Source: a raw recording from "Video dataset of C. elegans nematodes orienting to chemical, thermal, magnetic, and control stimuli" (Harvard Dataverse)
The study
The authors film groups of wild-type C. elegans in chemical, thermal, magnetic or control conditions and extract animal centroids by machine vision to compare migration strategies.

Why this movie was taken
It is one of many repeat assays, one movie each. Nominally 20-30 N2 day-1 adults were placed in a droplet at the centre of a 10 cm square of agar; they can crawl away only once it is absorbed, at an unrecorded time. Diacetyl (0.1%) was painted along one plate edge, out of view, 25 min before the assay. Assays were randomly rotated, so the gradient direction in the image is unknown. Single greyscale USB-microscope view, no fluorescent marker: worms are small bright curves that merge when clumped and may leave or re-enter. About the central 36 mm is seen, roughly 56 µm/pixel (inferred). 360 frames, 5 s apart, about 30 min (inferred; no timestamps); undulations are not resolved. Background subtraction and static dimming leave dark halos around clumps and dim worms that stay put. Fixed lines and marks are taken to be plate features, reflections or pen marks.

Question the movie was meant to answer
How do worms released together move over time in a linear chemical gradient, and do their paths share a direction?

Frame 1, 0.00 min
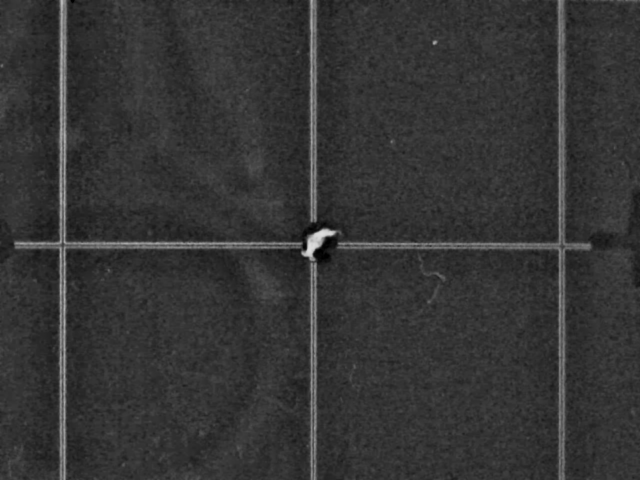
The system is a group of young adult *C. elegans*, each about 1 mm long, whose nervous systems must turn an odour gradient into a direction of travel. Diacetyl spreads from one plate edge through air and agar. Other work shows that the paired AWA neurons in the head detect it through the receptor ODR-10, with TRPV channels generating the response. Interneurons such as AIA, AIY and AIB then adjust behaviour in two ways: a worm suppresses reversals and sharp turns while concentration rises, and it bends its forward path gradually up the gradient. Body-wall muscles drive both by passing dorsoventral waves along the body. The movie asks whether these individual decisions give the group a shared heading once the liquid no longer holds it.

At this moment the worms have not dispersed. They form one merged mass about 2 mm across at the release point, too dense to count, and no separate animal is clearly visible on the surrounding agar. Surface tension in the droplet probably still holds them together, although its edge cannot be seen. A thin tip projecting from one end is probably part of a single worm's body. One frame cannot show movement, and this projection says nothing about where the odour lies.

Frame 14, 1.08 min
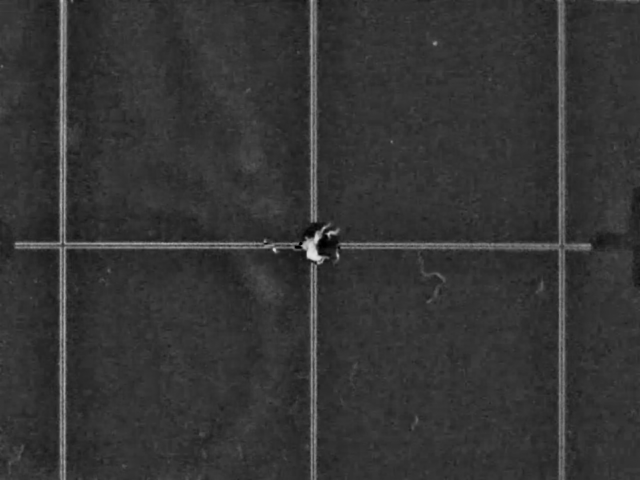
The droplet is losing its hold, and worms are starting to crawl away one by one. Two break free within about 20 s, so the liquid was probably already nearly absorbed at the start and held them more weakly than I suggested. This pair first travels out on the same side of the clump, then appears to split onto diverging headings. At roughly 0.2 mm/s, their pace fits ordinary forward crawling on agar, with body waves pushing against the thin surface film.

By 0.75 min another worm is out on the opposite side, and it or a close follower lies beside the clump there now. Most animals remain behind, but the mass has loosened from a compact body into a frayed one with several bodies projecting around it, probably as thinning liquid lets them gain traction.

These few exits show no shared direction. First headings probably reflect where each body lay at the droplet's edge, before AWA has had much concentration change to compare.

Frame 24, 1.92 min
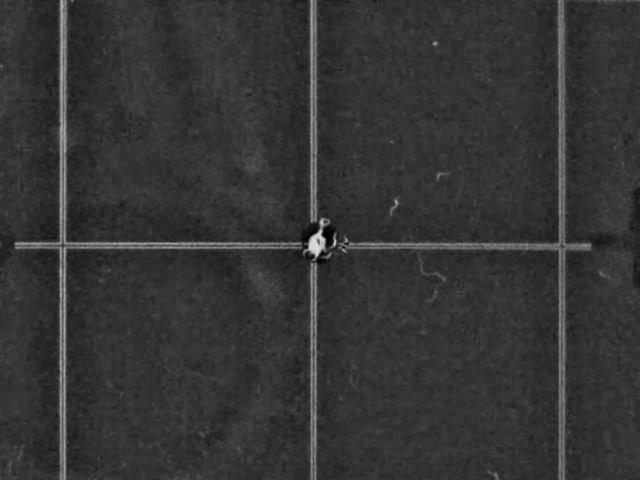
The clump keeps shedding worms one at a time, and two new escapees leave on the same side as the first pair. They follow about 10 s apart, then both veer the same way, covering roughly 0.2-0.25 mm/s, so crawling is fully established. Shared bending could be steering up an odour gradient, but the second worm might also be following the first's track, or both might have left where the film dried first.

The pioneers argue against a common heading so far. One runs several millimetres along one course, then turns sharply between 1.50 and 1.67 min and heads almost the opposite way. This resembles a pirouette, which in other work is promoted by AIB when odour falls, although such turns also occur spontaneously. Its partner reaches the edge of the view and moves along it.

The worm on the opposite side is no longer distinguishable and may have rejoined the mass. Most animals remain clumped; one has curled its projecting body into a loop, possibly a deep turn.

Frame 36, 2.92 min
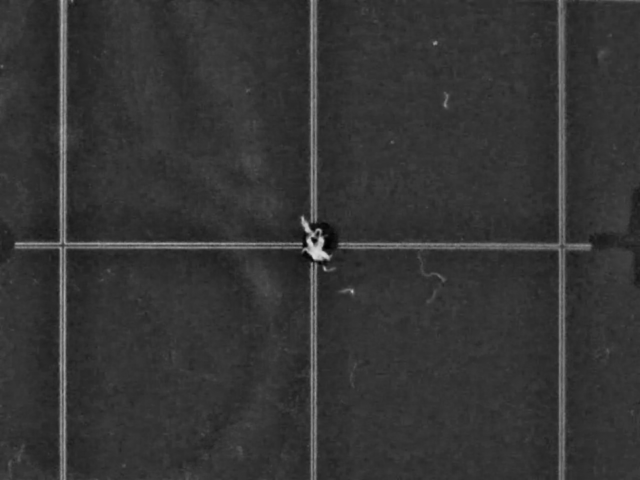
Two escapees that left together now make different decisions. The leader runs nearly straight for about 12 mm, holding close to 0.2 mm/s, with few or no large turns, as expected while forward-run circuits suppress turning. The follower first swings away from that course, then turns back sharply between 2.25 and 2.42 min. It next curves round through a loop and runs outward again at roughly 0.25-0.3 mm/s. Its turn could be a pirouette triggered by falling diacetyl, or a spontaneous one. Their parting weakens my suggestion that the follower was tracking the leader's trail.

The clump still holds most animals, yet its protruding bodies keep rearranging, so the worms are active and contact or residual liquid probably delays their exit. Worms appear beside it and vanish again, probably rejoining or skirting it. By 2.92 min one is clear on a course diverging from the earlier pair's, with another beside the mass. The early pioneer at the edge has gone from view. Departures favour one side, but headings do not yet agree.

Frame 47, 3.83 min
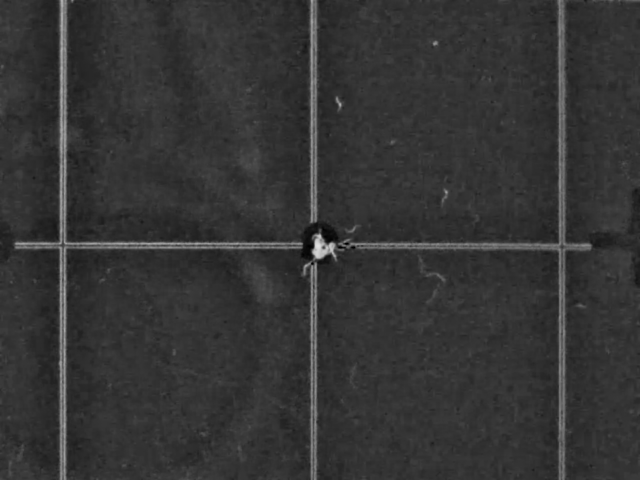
The group's exits are speeding up, and the free worms are now mostly in long forward runs, with a loose shared heading beginning to show. The animal that cleared the clump by 2.92 min crawls about 13 mm almost straight, near 0.24 mm/s, with no visible large turn. Another exits on the same side, then between 3.67 and 3.83 min bends toward the heading taken by two others: a worm already far out, which has left the view, and a new one from a different part of the clump. Such bending without a stop fits gradual steering, in which AWA input to AIY and other interneurons is thought to bias head bending, but one spontaneous curve would look the same.

Headings span roughly a quarter circle, so any agreement is weak.

Several bodies reach out around the clump at 3.25-3.33 min, then some are lost again, probably rejoining it. N2 is a solitary strain, so residual moisture or collisions explain this better than social aggregation.

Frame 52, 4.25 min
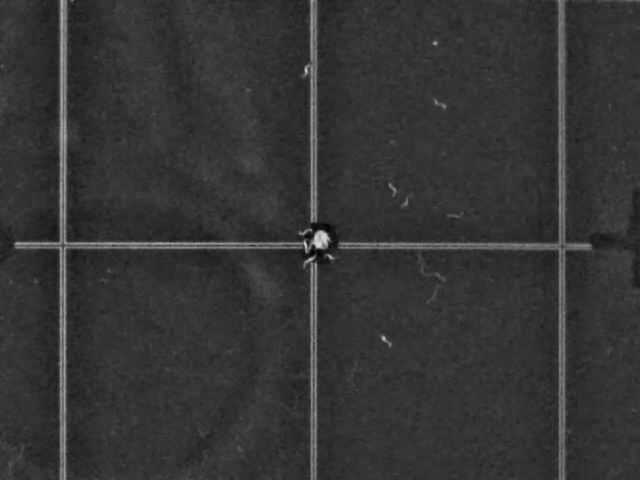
The clump is releasing worms faster, but they still choose different routes. Three escapees leave close together on the favoured side and separate within about 20 s: two bend toward the heading of a worm already running ahead, while the third continues on its own outward course. A fourth, clear by 4.00 min, crawls at roughly 0.28 mm/s on a heading about a right angle from that pair's. This widens the spread again and weakens the loose agreement I noted.

The two farthest worms show contrasting control. One keeps near 0.2 mm/s while curving gradually, which could be steering or spontaneous bias. The other curves more tightly, then makes almost no net progress between 4.17 and 4.25 min, probably a pause or brief reversal. Neither reveals the odour's direction.

By 4.25 min several bodies lie partly detached around a smaller core, including on the side that had released few worms. Drying probably now frees animals all round, so early one-sided exits may partly reflect uneven release.

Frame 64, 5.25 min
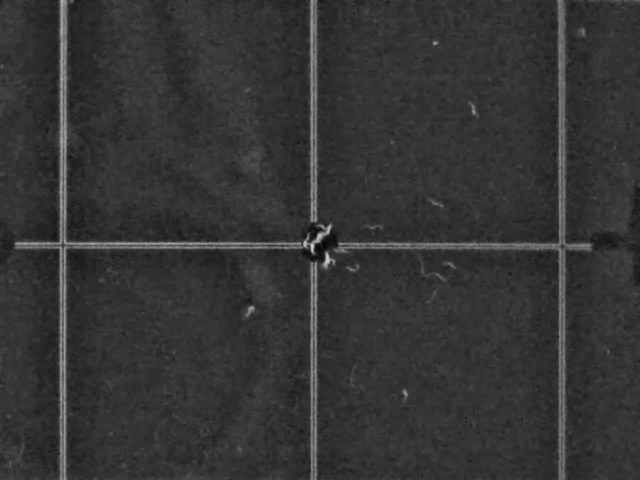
The clump loosens as worms leave it in a burst. Its compact core opens by 5.08 min into a few overlapping bodies with gaps between them, although many still crowd the release point. Six worms have passed 8 mm out since about 3.9 min, against five in all the time before. Drying probably restored traction, and each exit leaves fewer collisions for those behind.

Free worms show both ways of changing course. One far animal curls tightly at 4.42 min, probably an omega turn with its deep ventral bend, then leaves on a new heading and arcs smoothly through about a right angle. Another turns back after 4.92 min. Falling AWA input could trigger sharp turns and gradual steering could produce the arc, but spontaneous behaviour could explain either.

Two others run nearly straight at about 0.27 mm/s, and one leaves the view. All eleven worms that have passed 8 mm so far did so on the favoured half, ten of them within about 55° of one axis, so their headings spread over about a right angle but share a direction. Odour guidance or uneven release could both give this. A worm on the opposite side nearly stalls after 4.92 min while still changing posture.

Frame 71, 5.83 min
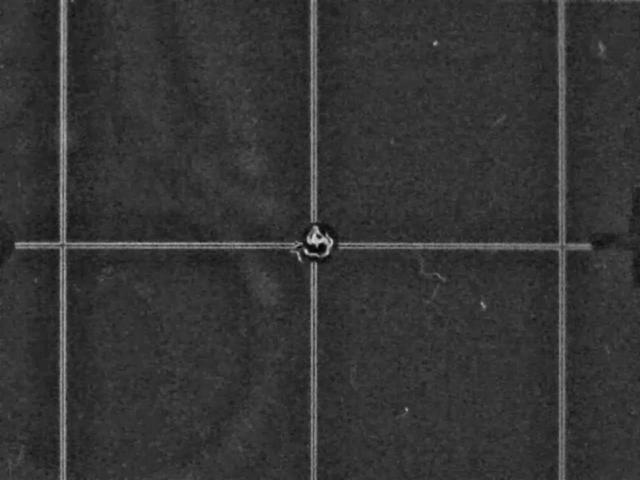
The release point is drawing worms back in rather than steadily emptying. Several bodies stretch out on both sides by 5.50 min, but none becomes a clear new escapee. By 5.83 min most lie curved around a ring about 2 mm across, with only one or two reaching past it: worms probably keep meeting the edge of a residual wet film, or each other, and turning along it.

The worm on the opposite side explains its near-stall: it coils tightly at 5.33 min, probably an omega turn, then runs at about 0.28 mm/s straight back and merges with the mass by 5.67 min. Falling AWA input could have triggered this, as could a spontaneous turn.

Another distant worm also doubles back after 5.50 min. One animal holds a straight run near 0.26 mm/s, while two others bend smoothly in different directions. Only the favoured side now has distant worms. Their momentary headings still disagree, yet all fourteen worms to pass 8 mm so far did so on that half. Odour-biased turning or steering would produce such a loose bias, and so would uneven release.

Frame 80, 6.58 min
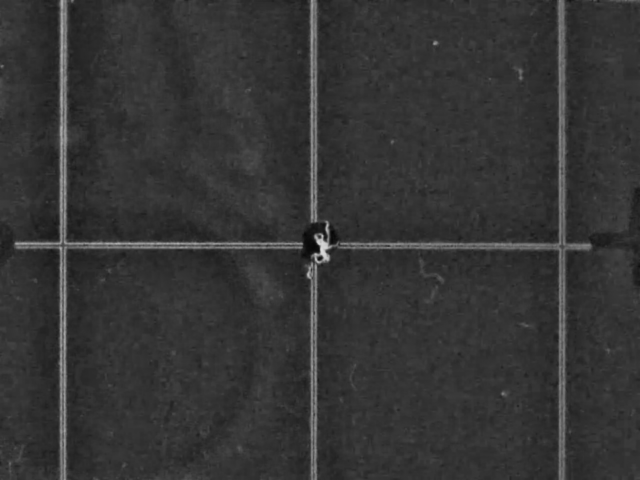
The group is still not acting as one: escapees change course independently while the release point takes animals back. One worm emerges on the sparsely used side by 6.08 min, but merges with the cluster again by 6.33 min. Another body lies just outside by 6.58 min, on a different side. The ring has collapsed into overlapping, looping bodies, so residual film or repeated contact probably still keeps animals there.

The clearest decision comes from a distant worm. It heads back toward the release point, retraces its path outward after 6.00 min, becomes compact at 6.33 min, then leaves on a new course. This fits a long reversal followed by an omega turn. In other work, AVA command interneurons drive the reversal and RIV and SMD neurons the turn; falling odour is one possible trigger. A neighbour curves into a similar heading.

A third runs outward at about 0.25 mm/s, while another enters from beyond the view, moving nearly the opposite way. Two matching headings therefore remain weak evidence for shared chemotaxis.

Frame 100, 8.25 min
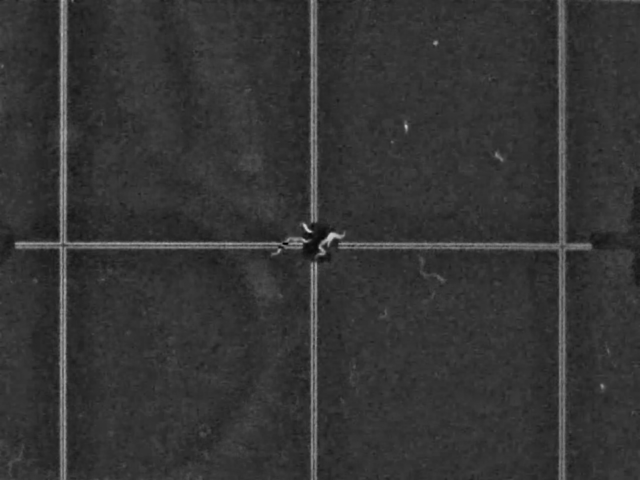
The release point is shedding worms in more directions, while distant animals still reorient separately. Three worms stand clear on the sparsely used side at 6.83 min. One continues to about 13 mm from the release point, reaching the edge of view by 7.83 min. It makes little net progress from 7.17 to 7.42 min, perhaps a brief reversal or pause, then runs at about 0.2 mm/s. This is the first long exit off the favoured half, but it runs roughly at right angles to that side rather than away from it. At least one companion probably rejoined the cluster.

On the favoured side, one new escapee runs outward at about 0.26 mm/s, whereas another slows within a few millimetres. A distant worm curves back inward, then shifts only slightly after 7.67 min. Falling AWA input could cause this local search, as could spontaneous turning.

The bodies overlap in a ring at 8.00 min, then open by 8.25 min, with two stretched out nearly in line on the sparse side. Residual film may be weakening, but earlier openings closed again. Fourteen of the fifteen worms that have passed 8 mm did so on the favoured half, so the group now has a loose shared direction even though single paths wander.

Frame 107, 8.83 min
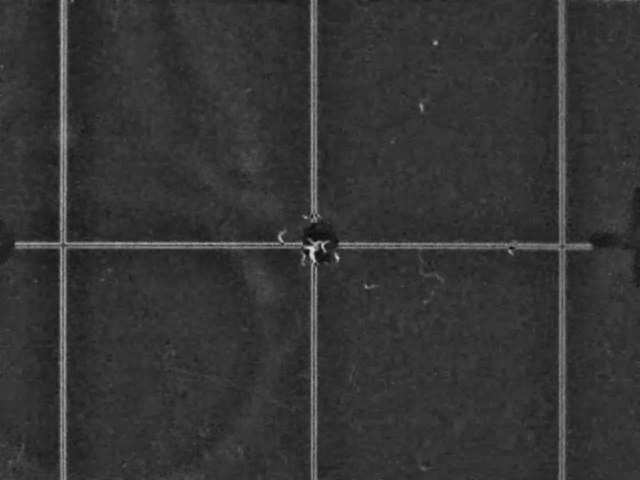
Several worms leave the release point and then bend back, so last note's wider shedding produced less dispersal than it suggested. Two animals clear by 8.42 min soon arc opposite ways: one curves through more than a right angle and heads partly back by 8.83 min, while its neighbour skirts the cluster to the sparse side. An escapee there turns back between 8.42 and 8.50 min and probably rejoins the mass, as may the slow worm that stopped nearby. These turns occur on open agar, so residual film cannot explain them all. In other work, recently food-deprived worms turn often in local search, with AWC and AIB promoting turns; that may be competing with AWA-driven chemotaxis here.

One distant worm retreats after 8.42 min, becomes compact at 8.67 min, then leaves on a new course, fitting a reversal and omega turn. Another curves gently into a nearly straight run of about 5 mm at 0.19 mm/s. Their headings are nearly opposite, although both are still on the favoured side. Any odour guidance therefore acts as a bias on wandering paths, not as a fixed course.

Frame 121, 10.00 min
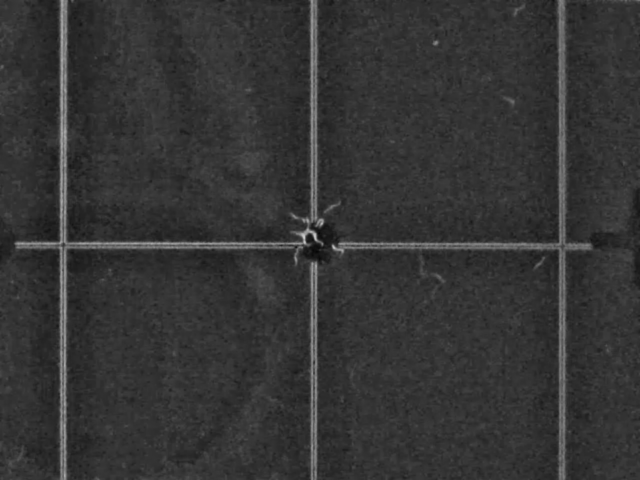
The group is now splitting into committed runners and worms that keep returning to the release point. The clearest runner leaves by 9.25 min and covers about 13 mm at 0.25-0.3 mm/s, bending through roughly a right angle without a visible stop. This fits gradual steering, in which AWA signals, relayed through AIY and other interneurons, bias head bending. An uneven body-bending bias could trace the same arc.

A distant worm turns back between 9.00 and 9.25 min, then runs near 0.2 mm/s, curving the opposite way. By 10.00 min both share an outward component, but their headings still differ by nearly a right angle. Another distant worm runs out of view by about 9.25 min.

Two other escapees, one on each side, go only a few millimetres before curving back, and probably touch the cluster by 10.00 min, when bodies radiate around it. Local search could explain this, as could attraction to residual moisture; in other work, worms sense humidity through AFD and FLP neurons.

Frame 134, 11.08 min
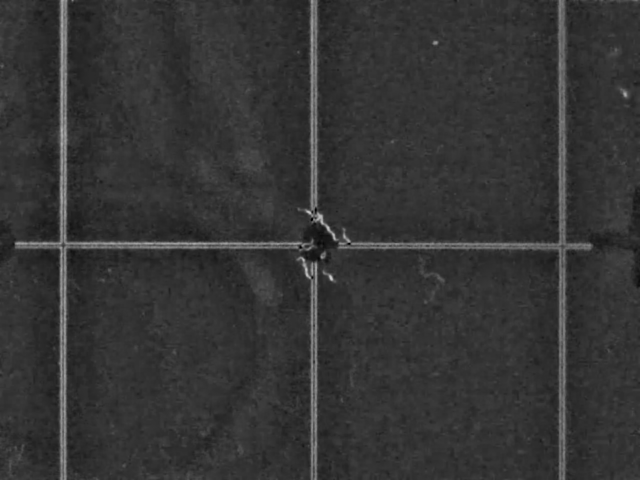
The two distant worms begin to agree on a heading by different routes, while those at the release point still rarely leave. The committed runner covers about 11 mm in 45 s, near 0.25 mm/s, curving gently without a visible stop. The other first doubles back, becomes compact by 10.33 min, then emerges running outward again, consistent with a reversal and omega turn. By 10.92 min it has probably bent toward the runner's heading, but the two come close enough that their identities become uncertain. AWA-guided correction would produce this convergence: a sharp turn to reset a poor course, then gradual steering to refine it. Two spontaneous curves, or one worm meeting the other's trail, would look similar.

Near the release point, one worm gets only 2-3 mm out by 10.50 min and probably rejoins by 10.75 min. Bodies repeatedly line the edge of the patch, and by 11.08 min they have separated into strings and single animals around it. That supports residual moisture or local search holding them there, rather than immobility.

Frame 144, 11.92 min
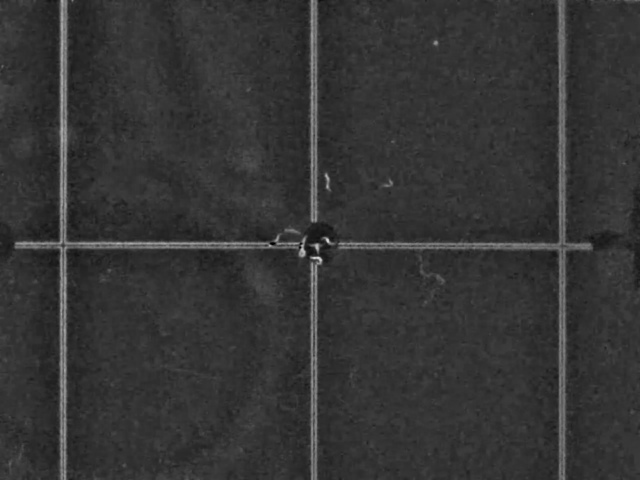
The release point has thinned enough for its remaining worms to be followed almost singly, and they alternate between crossing the patch and short trips beyond it. Bodies outside one edge are back at or inside it by 11.50 min. Others stretch across the interior at 11.75 min, so edge-following along a film cannot be the whole explanation. The patch's darkness is a background-subtraction imprint, not evidence of moisture. Local search, in which AWC and AIB activity favours turns, probably contributes.

Two worms now break out on headings about 50° apart. One runs about 2 mm between 11.75 and 11.92 min, near 0.22 mm/s, reaching roughly 5 mm out on the favoured side. Its neighbour probably coils at 11.75 min, then straightens with little net progress, perhaps after an omega turn. Meanwhile, two bodies extend almost in line on the sparse side, but neither has cleared the patch by more than about 2 mm.

The two converging distant worms have left view within about 10 s of each other, at nearby points on the favoured side. Their agreement therefore lasted until they left, which fits a shared goal but could still be chance.

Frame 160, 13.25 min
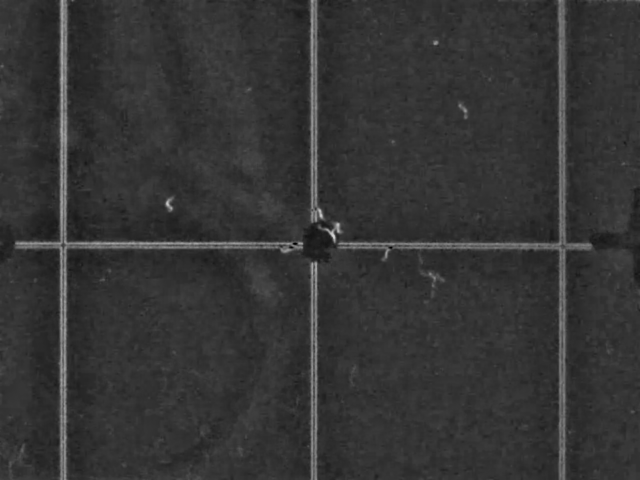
The two worms that had broken out together both abandon their outward headings, and now run back with a shared component toward the release point's level. One covers about 8 mm at 0.2-0.25 mm/s until 12.58 min, makes little net progress to 12.83 min, then runs back near 0.2 mm/s, fitting a reversal or omega turn. Its partner slows by 12.33 min about 7 mm out, swings through a right angle, runs some 6 mm to the sparse side by about 12.9 min and then curves through roughly another right angle at 0.16-0.19 mm/s. If AWA input was falling on the way out, a sharp turn in the first would correct its course, but the second ends up heading to the side few worms use. Spontaneous turning explains two animals equally well.

Around the patch, worms still leave and return. One gets about 3.5 mm out by 12.58 min and has probably rejoined by 12.83 min, consistent with local search. By 13.25 min the interior is nearly empty, with bodies crowding its edges and another worm about 4 mm away. About as many bodies lie within 3 mm as at 12 min, so the search has moved to the patch's margin rather than ended.

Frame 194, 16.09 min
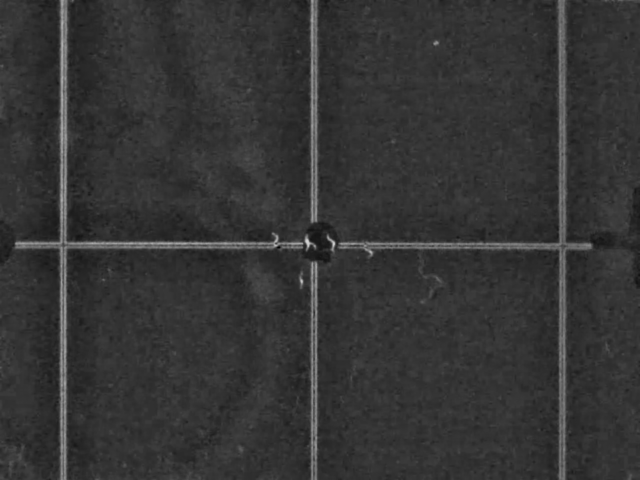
The group now separates into worms that disperse and a residual set that keeps searching the release point. Five worms commit outward and probably leave view, four of them on the favoured half. The worm already running back from its far point carries on across that half and has probably left by about 14.2 min. Two others take diagonal courses out, leaving around 14.7 and 15.7 min. A fourth first bends toward the sparse side, shifts little around 14.1 min, then turns sharply and runs out on the favoured side near 0.21 mm/s. The fifth, on the sparse side, doubles back after 13.75 min but then curves away and leaves there by about 15.4 min. The fourth path is what AWA-guided correction predicts: a sharp turn ends a poor course, then turning is suppressed. The lone dissenter does not contradict it, because biased turning shifts the odds without fixing each path.

By 16.09 min hardly any distant worm remains in view, and five or six lie within 3 mm of the release point, two of them inside the patch. They rearrange constantly yet make no clear long run. In other work, local search wanes after about 15 min off food [PMC4358340]; these worms do not yet show that shift, possibly because residual attractants or moisture retain them.

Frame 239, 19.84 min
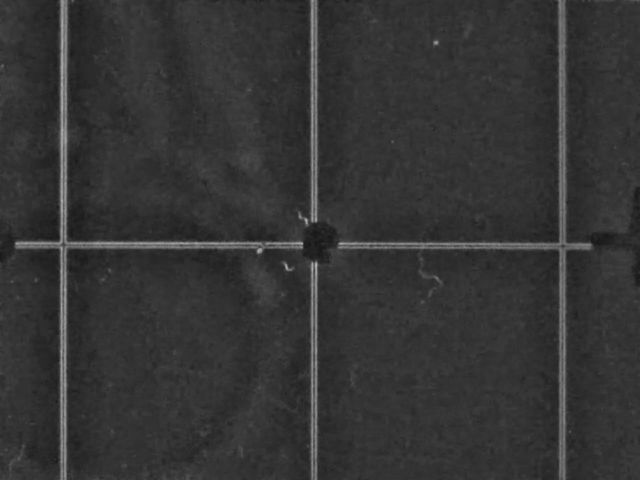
Part of the residual group now disperses: some worms commit to long runs, while the last few keep searching around the release point. By 16.67 min two animals lie about 7 and 9.5 mm away, one behind the other, having run out at roughly 0.2-0.28 mm/s. One has left by about 17.0 min; the other bends sideways and nears the edge of view by 17.34 min. A third sets off after 18.2 min on a course more than a right angle from theirs, near 0.14-0.18 mm/s, and is about 15 mm out and close to the edge at 19.84 min. All three pass 8 mm out on the favoured half, but near its margins, so they support a common diacetyl heading only weakly.

Three worms remain within about 3.5 mm. They shift from one flank of the patch to another and also cross it, as at 17.92 and 18.9 min, so the release point itself is still being searched. Declining AWC- and AIB-driven turning could release animals at different times, while traces of attractant or moisture could keep drawing the rest back.

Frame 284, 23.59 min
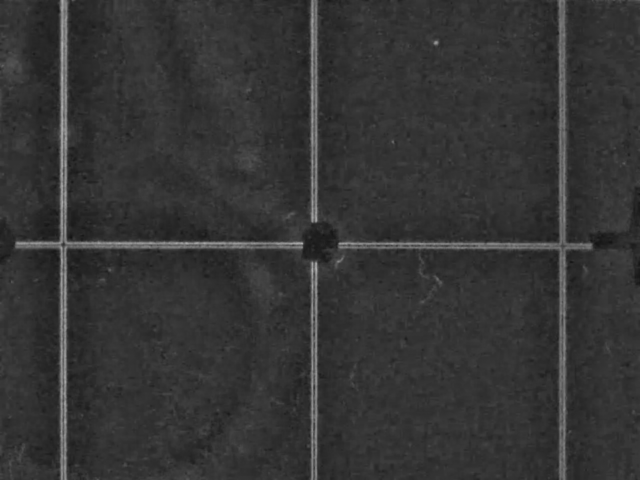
Two worms keep searching the release point after most of the group has gone, while a third makes the clearest journey of this stretch. Three lie within a few millimetres at 20.50 min. One sets off soon after and is about 4 mm out at 21.09 min and 8 mm out by about 21.9 min. It then turns back along its own path for some 4 mm, bends through about a right angle onto the favoured side and is 15 mm out by 23.59 min, averaging about 0.17 mm/s. A sharp turn followed by a long run is how falling and then rising AWA input should redirect a worm, although one spontaneous turn would look the same.

The other two stay near the patch throughout, switching flanks and crossing it at about 20.8, 21.6 and 22.8 min, so they crawl and turn rather than rest. They linger beyond the roughly 15 min after which local search usually wanes [PMC4358340]. Traces of bacteria or other attractants could keep re-triggering turns. Chance alone may also suffice: individual worms vary widely, as expected if each samples a slowly falling turn rate [PMC12310198].

Two distant worms dip back into view at the favoured side and leave again there. All distant animals are on that half, but those from beyond the view cannot be traced to their start.

